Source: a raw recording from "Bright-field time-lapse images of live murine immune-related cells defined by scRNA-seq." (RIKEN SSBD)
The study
The depositors filmed single live mouse cells, then isolated each with an automated cell picker and assigned its type by single-cell RNA sequencing. One set covers three cell lines (T cell, leukemia, hematopoietic progenitor), apparently imaged as a mixture (inferred from the file name); another covers primary blood CD4+ T, CD8+ T and B cells.

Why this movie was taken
It is one of many single-cell recordings linking label-free images to sequencing-defined types; it was not chosen for any event. This cell was assigned to the leukemia line. No treatment, stimulus or control is recorded; medium, temperature and substrate are unknown. Greyscale bright field, 20x objective, one focal plane; brightness is optical contrast and depends on focus, not a reporter. 30 frames, 1 min apart, 0 to 29 min. The field is a 32 x 32 µm crop, enlarged 4x to 0.08 µm per pixel, with fixed contrast and no frames dropped or averaged. The crop appears re-centred on the cell in each frame (inferred), so travel across the dish cannot be read. No scale bar, clock or structure labels are visible in the two frames seen.

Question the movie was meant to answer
What do the shape, outline and internal texture of this cell look like over 29 min, and do they change?

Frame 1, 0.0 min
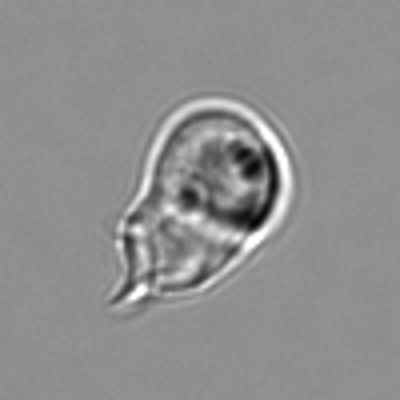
This is a single mouse leukemia-line cell, its membrane backed by an actin-myosin cortex that sets its shape. In white blood cells generally, a cortex under even tension rounds the cell up. Local actin assembly pushes protrusions out, while myosin contraction squeezes the body and pulls in the rear, so a polarised outline reflects an imbalance between these forces. With no stimulus recorded, the movie probes the cell's own shape changes and internal rearrangement over half an hour, later tied to its sequencing-defined identity.

The cell starts clearly polarised, about 20 µm long including its tip and 11 µm across. A smooth, rounded body narrows into an angular, folded region ending in a thin pointed process, which suggests local adhesion or tension at that end. The process could be a trailing uropod or retraction fibre, or an exploring protrusion; one frame, in a crop that hides travel, cannot decide.

The rounded part probably holds the nucleus, with a curved boundary separating it from the cytoplasm of the tapered end. The compact dark bodies, 1–2 µm wide, could be nucleoli, or granules or droplets lying over the nucleus. The intact outline and lack of obvious blebs give no sign of death.

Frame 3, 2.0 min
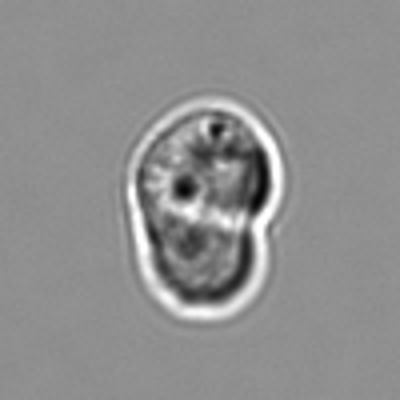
The cell is rapidly remodelling its cortex, switching within two minutes from a pointed, angular end to a smooth, blunt lobe. By 1 min the pointed process has given way to a faint, thin fringe, and a granular lobe bulges from another side. By 2 min both are gone, and a rounded lobe about 10 µm wide joins the main body at a one-sided notch. Such quick turnover argues against a stable uropod and fits short-lived, probably actin-driven protrusions. Myosin contraction may then have drawn them in and pushed cytoplasm into the blunt lobe, although detachment and rounding of the old end could look similar. The thicker rim could mean a taller lobe or a focus shift. The notch alone is not evidence of division.

One dark body stays beside the curved boundary, while the outer pair shifts and changes appearance. At 1 min both lie at the margin of the probable nucleus, making granules or droplets likelier than nucleoli.

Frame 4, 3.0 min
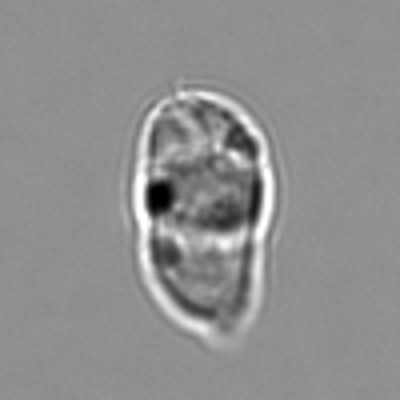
The cell is re-polarising: it lengthens from about 18 to 20 µm and narrows by roughly 1 µm, and the blunt lobe tapers again to a short tip. The tip's faint, open-looking edge suggests a thin protrusion, probably pushed out by new actin assembly, while cortical tension along the sides could narrow the body. A tip held by adhesion as the rest pulls away would look similar. Its return after one minute supports a cycle of brief extensions and withdrawals over a single lasting retreat.

The one-sided notch has relaxed into shallow waists on both sides, which fits a changing cortical contraction. The pale band inside persists here, but no furrow deepens, so division remains unsupported.

The strongest dark body now lies against the cortex, about 2 µm from its earlier place if it is the same one. This favours a mobile cytoplasmic granule or droplet, although cell rolling could contribute; its darkening may be focus. The middle zone between two pale bands could be the nucleus, but its position is now less certain.

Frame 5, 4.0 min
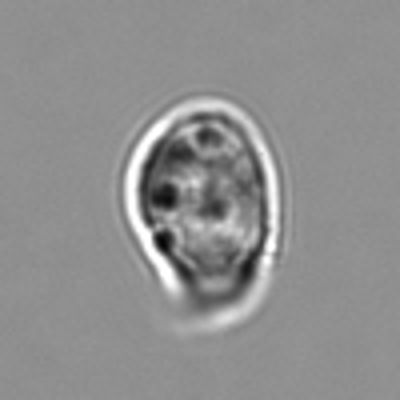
The cell is shortening and filling out again, from about 20 to 18–19 µm long while widening by roughly 1 µm, as its tapered end opens into a broad, blunt cap. Both waists have smoothed away, which probably reflects relaxed or more evenly shared cortical tension along the sides, letting cytoplasm spread sideways. The cap's margin is faint and partly open on one side, so it could be a thin new protrusion replacing the narrow tip, or the old tip withdrawing out of focus. Either way, the same end keeps remodelling while the opposite end stays rounded, so the cell keeps its axis.

The two pale bands have broken up, which weakens the earlier reading of the zone between them as the nucleus. A curved inner boundary now separates the granular interior from the cap; it could be the edge of the nucleus or of organelle-rich cytoplasm. Two dark bodies persist along one side, one now slightly off the cortex, which fits cytoplasmic granules or droplets. Other dark patches have rearranged, through internal movement, cell rolling or focus.

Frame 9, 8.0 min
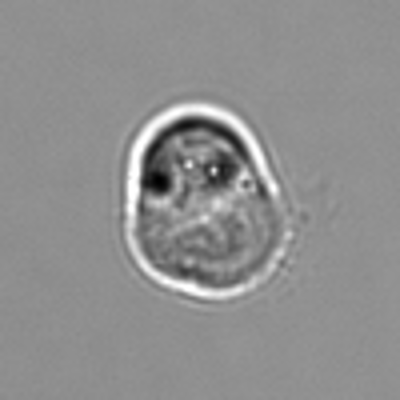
The cell passes through a full cycle of protrusion, rounding and renewed protrusion. By 5 min the blunt cap has become a rounded lobe behind a one-sided notch, while a thin, folded veil fans out from the opposite flank. Both are gone at 6 min, leaving a nearly round cell about 15 µm long, probably because cortical contraction and withdrawal briefly evened out its tension. A thin sheet reappears near the same corner at 7 min, and by 8 min a ragged, faint fringe runs along that flank. This probably reflects new actin-driven ruffling, though fine strands left by retraction could look similar.

The earlier claim that the cell keeps its axis was too strong, since polarity nearly vanishes at 6 min, but protrusion does return to the same general region. The notch again disappears, further weakening the case for division.

One dark body stays at the same side of the cortex and slightly bulges the outline at 6–7 min, so this granule or droplet now seems held there. Smaller bright and dark spots rearrange deeper inside, fitting moving vesicles or droplets, or focus changes.

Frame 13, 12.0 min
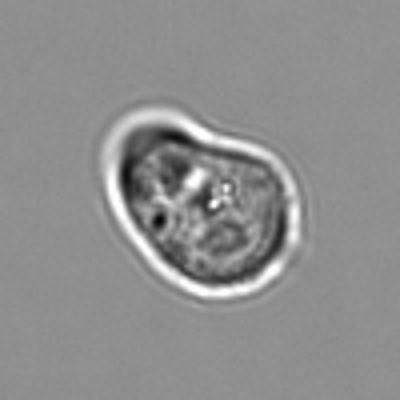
The cell makes and withdraws another protrusion, then pushes out a different kind of bulge elsewhere. By 9 min it is pear-shaped and about 17 µm long, with a ragged veil at its tapered end. By 10 min the body has rounded to about 15 µm and a folded flap stands on the flank. The flap is gone at 11 min, probably pulled in by cortical contraction, though it could have folded out of focus. Such turnover fits actin-driven ruffling.

At 12 min a smooth, blunt lobe with a one-sided notch swells from the previously rounded end, and the cell lengthens from about 15 to 17 µm. Its clear margin, free of granules, suggests cytoplasm flowing under pressure into a region of weaker cortex, as in a broad bleb. This shows protrusion is not confined to one region, as earlier notes implied.

The main dark body, if it is the same one, lies deeper at 10 min and near the cortex again at 11 min, so it is not firmly held there.

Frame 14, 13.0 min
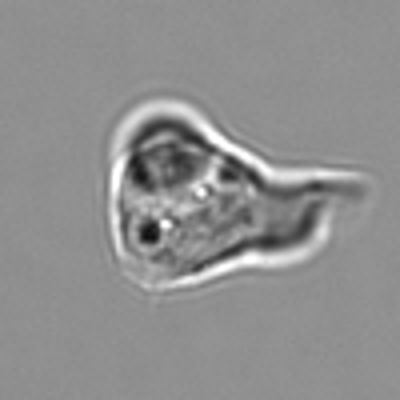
The cell breaks its rounded shape again, throwing out a broad lobe and a thin finger from the side opposite the bulge seen a minute ago. The new lobe reaches about 6 µm beyond the granular body and is about 7 µm wide; the finger adds another 3 µm or so. The lobe's smooth interior, sharply bounded from the granules, fits either a dense actin network that excludes organelles or cytoplasm squeezed in behind weakened cortex. The finger favours some actin support, but it could also be a folded sheet edge or a strand held by adhesion as the body pulls back.

The main body narrows as the lobe forms, consistent with contraction helping to push cytoplasm forward. The earlier bulge persists as a rounded end, so two regions now stand out from the body at once.

The main dark body remains near the same flank, and its larger appearance is probably focus. Bright spots have rearranged around it, probably vesicles or droplets carried by flow.

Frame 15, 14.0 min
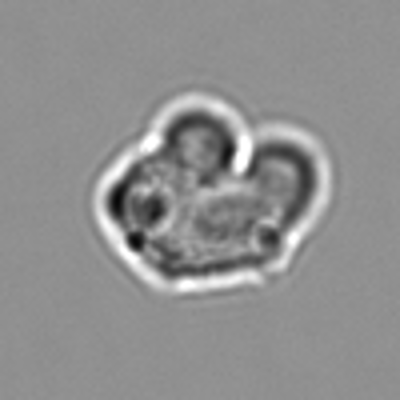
The cell has drawn in its thin finger and now carries two smooth, rounded lobes side by side, each about 6 µm wide and parted by a sharp cleft 3-4 µm deep. Their even curvature, narrow bases and nearly granule-free interiors fit broad blebs: cortical contraction probably pressurises the cytoplasm, which bulges out where the cortex is weak or loosely attached to the membrane. The cleft would then be a strip of cortex that held. One lobe may be the previous one reshaped and the other the older rounded end, but rolling within the minute could also bring new lobes into view.

The opposite side is flatter, perhaps under stronger cortical tension. The cleft separates the lobes without cutting across the granular body, so it does not indicate division. Two large, reversible-looking lobes on an intact cell are not evidence of death.

Dark bodies now lie near both ends of the body, two of them ringed by pale halos. They could be vacuoles or droplets, but focus prevents matching them to the earlier ones.

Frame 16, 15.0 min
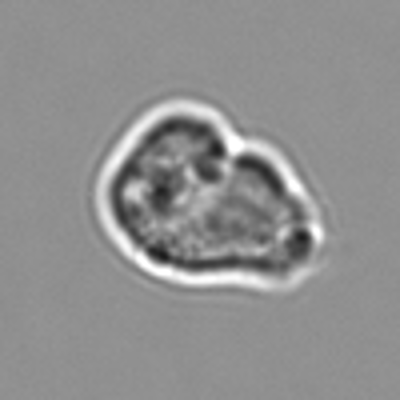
The cell is taking its two lobes back into the body, and within a minute the deep cleft between them shrinks to a notch about 1 µm deep. One lobe has broadened into a rounded end where granules now lie close to the edge, while the other has flattened into a low shoulder. This fits bleb recovery: in other cells, actin and myosin rebuild a cortex under the bulging membrane and pull it in within a minute or two. Cytoplasm refilling the space between the lobes, or rolling of the cell, could also contribute. The quick loss of the cleft further weakens the case for division.

The far end now tapers, with a faint margin that may be a thin new protrusion or a retracting edge. A dark body, probably the haloed one seen there before, now lies almost against the membrane at this tip, perhaps carried by flow as the neighbouring lobe collapsed. The other large haloed body has lost its clear ring, possibly through focus.

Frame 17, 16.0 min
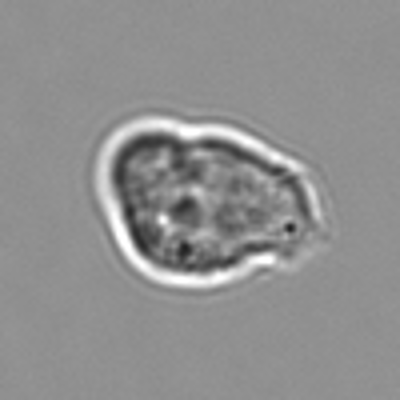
The cell has taken up most of its paired lobes and restores a single long axis, with one rounded end and one tapered end. The low shoulder has merged into a nearly straight flank and the notch is now only a shallow dent, as expected if a contractile cortex has rebuilt beneath the former bleb membrane. The dent still marks off the rounded end, so the lobe there may not be fully absorbed. A dark streak also runs inward from the dent, where dark patches lay a minute ago. It may be a remnant of the infolded cortex, so those patches need not have been granules.

At the tapered end, the opposite flank has pinched inward and a thin, faint, ragged fringe spreads beyond it. The cell has probably returned from blebbing to actin-driven ruffling here, although a retracting edge leaving strands could look similar. The body narrows by only about half a micrometre while its length barely changes, so any contraction along the flanks is slight.

The dark body at the tip now looks about 1 µm wide and sits further from the membrane, so it is not fixed there; its shrinkage is probably focus.

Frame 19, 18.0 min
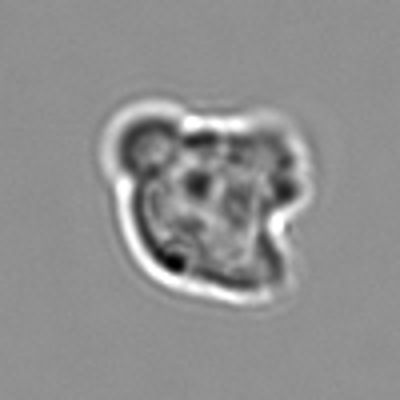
The cell fails to settle on one axis and becomes multi-lobed again. At 17 min it pushes a thin, blunt lobe about 3 µm beyond the tapered end, while a second dent appears opposite the lingering one near the rounded end. By 18 min this end is pinched into a smooth knob 4–5 µm wide. The cell loses only about a micrometre from its longest span, to about 18 µm, but broadens from about 13 to 15–16 µm. Local cortical contraction probably tightened the neck and squeezed cytoplasm into the knob as a bleb; a contracted, uropod-like rear would look much the same, with the thin lobe at 17 min as its front.

On the opposite side, a deep notch now separates a faint-edged lobe from an angular corner. The lobe could be a bleb or a thick ruffle, and rolling may have turned it into view. These uneven pinches do not cut the cell in two, so division remains unsupported.

One large inner dark body persists near the centre, while another now lies against the cortex, probably a granule or droplet. The small one at the tip appears about 5 µm further in at 17 min, if it is the same, fitting cytoplasmic flow or rolling.

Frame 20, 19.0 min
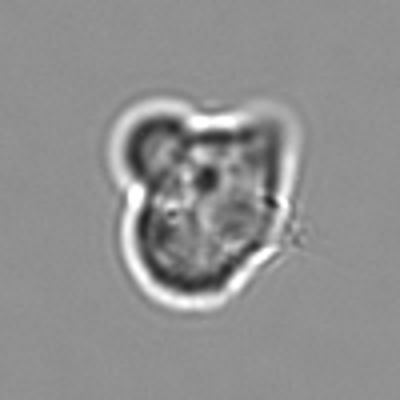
The cell keeps its knob while reworking the opposite side, an arrangement that begins to look like a front and a rear. The smooth knob, still about 5 µm wide, outlasts the minute, and a deeper dent marks its neck, so cortical contraction there is probably holding it pinched. It could be a bleb stabilised by a new cortex, or a uropod, the contracted tail that myosin maintains in polarised T cells opposite an actin-rich front (PMC3619129). Two other cells of this leukemia line, filmed the same way, carry a smooth stalked knob opposite ragged veils for nearly the whole half hour, which favours a uropod-like rear. No marker or travel track confirms it, and a neck folded by rolling would look similar.

Across the body, the deep notch has filled and the angular corner has withdrawn, leaving a nearly straight flank that meets the other side at a blunt point. Very fine, faint strands extend a few micrometres beyond this point. They could be retraction fibres still attached to the dish, with tension straightening the flank, or thin new protrusions; their faintness prevents a firm choice.

The large inner dark body stays near the centre, but the one against the cortex is no longer recognisable there. A small ringed body about 4 µm further in could be the same granule, but the match is uncertain.

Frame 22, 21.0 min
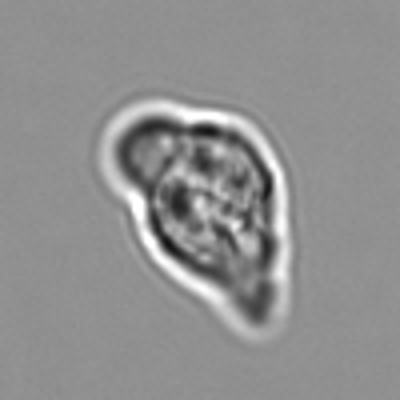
The cell rounds up, then re-polarises with its knob at one end and a new tapered process at the other. By 20 min the straight flank has rounded out and the fine strands are gone, leaving a nearly spherical body about 11–12 µm wide. Attached strands letting go and cortical tension evening out would explain this, though withdrawn ruffles could look similar.

The knob persists at about 5 µm even while the rest of the cell rounds. A sharp line crosses its base at 20 min, perhaps old cortex beneath a bleb, or just overlap of the two rounded surfaces. By 21 min its neck has broadened and the line is weaker, so the pinch is relaxing, which argues against division.

At the same time, the opposite side narrows into a smooth process and the cell lengthens from about 16 to 20 µm. Its nearly granule-free tip suggests pressure- or actin-driven protrusion, and if the knob is a uropod-like rear, this process is the front. A rear drawn out by adhesion remains possible.

The central dark body fades as a patch near the neck darkens, probably through focus or rolling.

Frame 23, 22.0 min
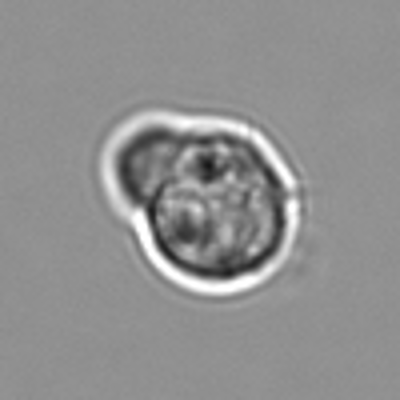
The cell pulls its new tapered process fully back into the body within a minute, shortening from about 20 to 16 µm, while the knob at the other end remains. The vacated end is now a smooth curve, and the body fills out to about 11 µm across, as expected if cortical contraction returned cytoplasm from the process. Release of an adhesion holding the tip could give the same recoil. Either way, the process was too brief to be a stable trailing rear.

The knob is still about 5 µm wide, with one shallow side and one sharp notch at its neck. It has outlived protrusions on the other side, which fits a uropod-like rear or a bleb held by its own cortex, and it offers no sign of division.

One flank has straightened between two corners, and a faint smudge lies just outside the cell below a gap in its rim. These may mark a very thin protrusion or leftover attached strands, too weak to distinguish.

Two dark bodies remain recognisable. If matched correctly, the one nearer the notch has moved 2–3 µm deeper and the pair has spread from about 3.5 to 5.5 µm apart, so the retraction stirred the interior, or the cell rolled.

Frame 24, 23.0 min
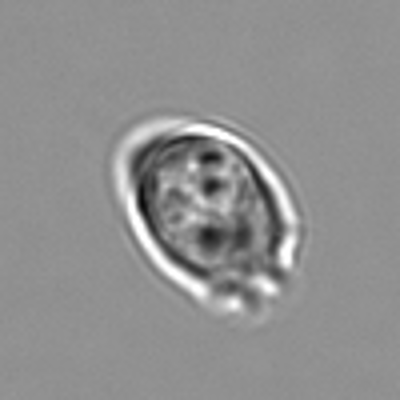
The cell's knob drops out of profile and ruffling opens at the opposite end. Where the knob stood, only a thin crescent about 1–2 µm deep remains outside a curved inner line, and both neck dents are gone. The contractile cortex may have pulled the knob in, with the inner line a remnant of the cortex at its old base. The soft, wide rim on that side fits equally well a knob tilted out of focus behind the body, and one view cannot decide. Either way, the knob has shown no furrow closing across its base, so it does not look like a dividing daughter.

The far end opens into a ragged, folded fringe about 5 µm wide, while smooth flanks converge on it. The cell narrows by 1–2 µm but stays about 16 µm long, so the fringe takes the place of the lost knob in its length. This fits actin-driven ruffling, perhaps fed by cytoplasm displaced from the knob. It arises near the smudge seen a minute ago, favouring an early thin protrusion there over leftover strands, though a tethered, retracting edge remains possible.

Two dark bodies now lie where one was distinct near the former neck, and a second pair sits toward the fringe, probably through rolling, flow or focus.

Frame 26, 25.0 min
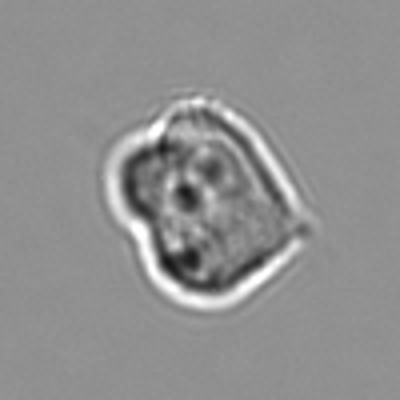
The cell drops its ragged fringe and, within a minute, spreads a very thin sheet at the other end; a minute later the sheet is gone too. At 24 min the old fringe has smoothed into a tapered corner, while an almost transparent veil reaches about 5–6 µm beyond the opposite end. Its straight edge continues as a dark line across the body, suggesting a folded sheet. Actin-driven ruffling is likely; a thin bleb is possible. By 25 min a low, granule-poor bulge stands there, perhaps the veil drawn in or filled with cytoplasm.

A lobe about 8 µm wide also stands beside the veil by 24 min and persists between two notches. It lies within about 10° of where the knob was at 22 min, so the knob has either rolled back into view or re-inflated at the same site. Such a lasting site fits a uropod-like rear, but a veil so close beside it, only about 60° away, shows that any front–rear order is loose.

Two straight flanks now meet at a small pointed corner, suggesting tension on an adhesion there. The central dark body stays nearly in place, so the interior moves less than the cortex.

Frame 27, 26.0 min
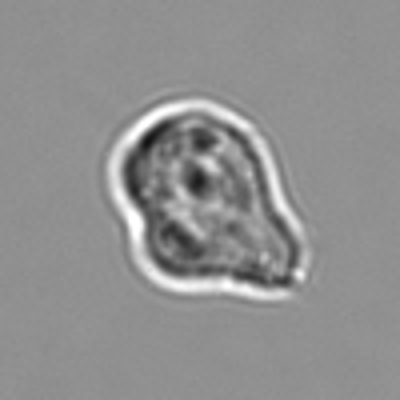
The cell smooths out one end and concentrates its protrusion at the other, becoming pear-shaped: about 18–19 µm long and 11–12 µm across the body. The low bulge, the upper notch and the folded line along the flank are gone, leaving one rounded end. A contractile cortex has probably pulled the bulge in, though some rolling could also hide the folds. The second notch persists but is shallower.

Where two straight flanks met at a small point, a blunt lobe now projects, with slightly concave sides. Cytoplasm pushed from the contracting body, or new actin assembly, could fill it. A bright dot beside a gap in its rim may be a thin fold or a remaining attachment, so the adhesion I suggested there is neither confirmed nor excluded.

The three main dark bodies, if matched correctly, keep their spacing of about 3 and 5 µm but fall more nearly into line, fitting modest internal flow better than simple in-plane rotation. The lowest looks elongated, perhaps two granules or droplets coming apart in view.

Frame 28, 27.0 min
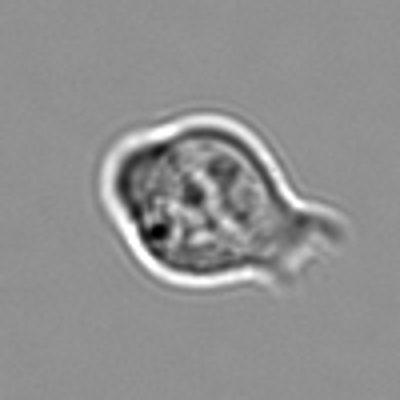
The cell has turned its blunt lobe into an open, ragged ruffle and now has a rounded body with a thin fringe at one end. The fringe spreads about 7 µm across and 4–5 µm beyond a narrowed neck. Its faint, folded, granule-free texture fits a thin actin-driven sheet better than a smooth, pressure-driven bleb, although a tethered edge being pulled out could look similar. The bright dot seen at this end a minute ago was probably an early fold of the sheet, which weakens the case for an attachment there.

At the other end, the old flank notch has smoothed out and a shallow dent has formed elsewhere, as local cortical tension shifts.

If matched correctly, the two outer dark bodies both swing roughly 30–40° the same way around the nearly stationary central one, without the protrusion following. This suggests the interior turned beneath the cortex, or the cell partly rolled. The outer body nearest the cortex is now compact and very dark, so its earlier elongation no longer clearly suggests two separating granules; focus may explain both.

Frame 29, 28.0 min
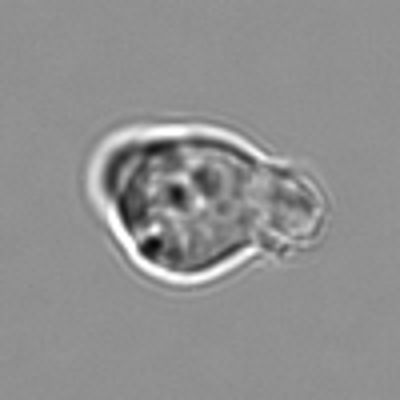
The cell replaces its open, ragged fringe with a closed, rounded lobe at the same end, about 6 µm wide and reaching 4–5 µm beyond the neck. The lobe's weak contrast, fine rim and streaky interior fit a thin actin-driven sheet whose edge has rounded or folded over. Cytoplasm entering a thin bleb could look similar, and a small folded remnant beside the neck suggests some of the old ruffle persists.

At the opposite end, the flank dent has nearly smoothed out and a shallow cap about 1–2 µm deep now lies outside a curved inner line. It lies close to where the earlier knob and lobe stood, so it may be the same uropod-like site coming back into profile, or a bleb lifting off older cortex there; overlapping folds are possible.

If matched correctly, the two outer dark bodies now shift by about 20° or less in opposite senses around the central one, while the protrusion swings roughly 25°. The interior's earlier turn therefore did not continue; local flow or slight rolling explains this minute better. The body nearest the cortex now presses against it, still very dark.

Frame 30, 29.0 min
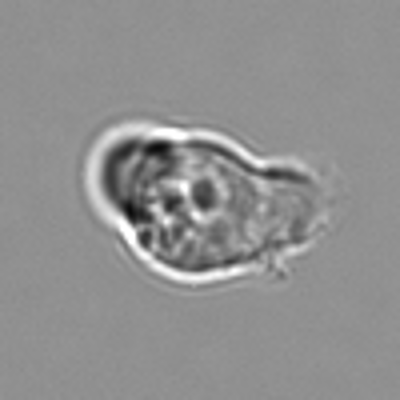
The cell extends at both ends, with a ragged sheet at one and a smooth cap at the other. The closed lobe reopens into a ragged, faint-edged end, and one side of the neck fills in while the other stays concave, leaving a broad process about 7 µm wide. This favours a remodelling actin-driven sheet over a sealed bleb, with cytoplasm probably entering its base. A small tuft stays beside the neck, either a leftover fold or attached strands.

At the opposite end, the shallow cap deepens to about 3 µm, with dents on both sides and curved lines inside. It again stands at the site of the earlier knob, directly across from the ruffle, as a uropod would in a polarised white cell. A bleb over older cortex or overlapping folds remain possible, since travel cannot be read.

The very dark body at the cortex gives way to several smaller, weaker ones, while another turns compact and haloed after moving about 1.5 µm; focus or slight rolling probably contributes.

The movie ends with the cell intact and undivided. Its outline has alternated between ruffling, lobe formation and rounding without settling into a lasting shape, although the smooth lobe kept returning to one side over the last ten minutes or so.

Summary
This leukemia-line cell is shaped by a cortex of actin and myosin, which were not labelled. Actin assembly probably pushes out thin ragged sheets, while cortical contraction rounds the body and may force cytoplasm into smooth blebs where the cortex is weak. The cell starts polarised, with a pointed process (0 min) that is gone by 2 min. It then alternates between tapering, rounding (6 min) and ragged veils or flaps (5–10 min). Broad smooth lobes join in from 12 min, paired across a cleft at 14 min and mostly taken back by 16 min. A narrow-necked knob stands from 18 to 22 min and shows only as a shallow crescent at 23 min as a ragged fringe opens opposite; a lobe stands at the same site again from 24 min. The knob may be a bleb, or a uropod-like rear facing a ruffling front. Both ends protrude at 29 min. Dark bodies, probably granules or droplets, shift inside. The cell stays intact and undivided, with no clear sign of death.

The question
The movie answers this partly. Shape and outline are clear: the cell changes almost every minute, from about 14 to 20 µm long, between tapered (0 min), lobed (12, 14 min), pinched and notched (18 min), nearly round (6 min, and 20 min apart from the knob), fringed (23 min) and double-ended (29 min) forms. Internal texture also changes: granular cytoplasm surrounds 1–2 µm dark bodies and bright spots that rearrange, while many lobes and fringes hold few granules. However, one focal plane cannot separate organelle movement from rolling or focus, and the nucleus was never securely identified. Restless shape change is not peculiar to this cell: three others of the line also ruffle and reshape throughout, two with a lasting knob. That is too few to define the line, and travel is hidden.

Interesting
1. From 17 min the smooth lobe and the ragged or tapered protrusion mostly lie 140–180° apart, which suggests a loose front–rear polarity with the knob as a uropod-like rear. Polarised T cells have a contracted tail opposite an actin-rich front (PMC3619129), and some leukemia cells polarise without added stimulus (PMC7010256). Two other cells of this line hold a knob opposite veils for nearly the whole recording. Confidence is moderate for the arrangement and low to moderate for its identity: at 24 min a veil spread only about 60° from the lobe, and rolling could mimic opposition. Uncropped tracks and uropod markers such as phosphorylated ERM proteins would test this.

2. The knob stands clearly for about five minutes, and a lobe is again at its site a minute or two later, whereas ordinary blebs retract over 1–2 min (PMC4632591). Some cells do keep a large bleb without retracting it (PMC9337749), so a stabilised bleb remains an alternative to a uropod. Confidence is moderate for the persistence and low for the cause. Imaging membrane and cortex every few seconds, with and without myosin inhibition, would help.

3. A compact dark body, sometimes haloed, often sits near the centre (18–19, 24–29 min) while the outline remodels. It could be a nucleolus, vacuole or droplet anchored against flow. Confidence is low, because its identity is not continuous and the crop may re-centre on the cell. DNA, lipid and lysosome dyes with focal stacks would distinguish these.

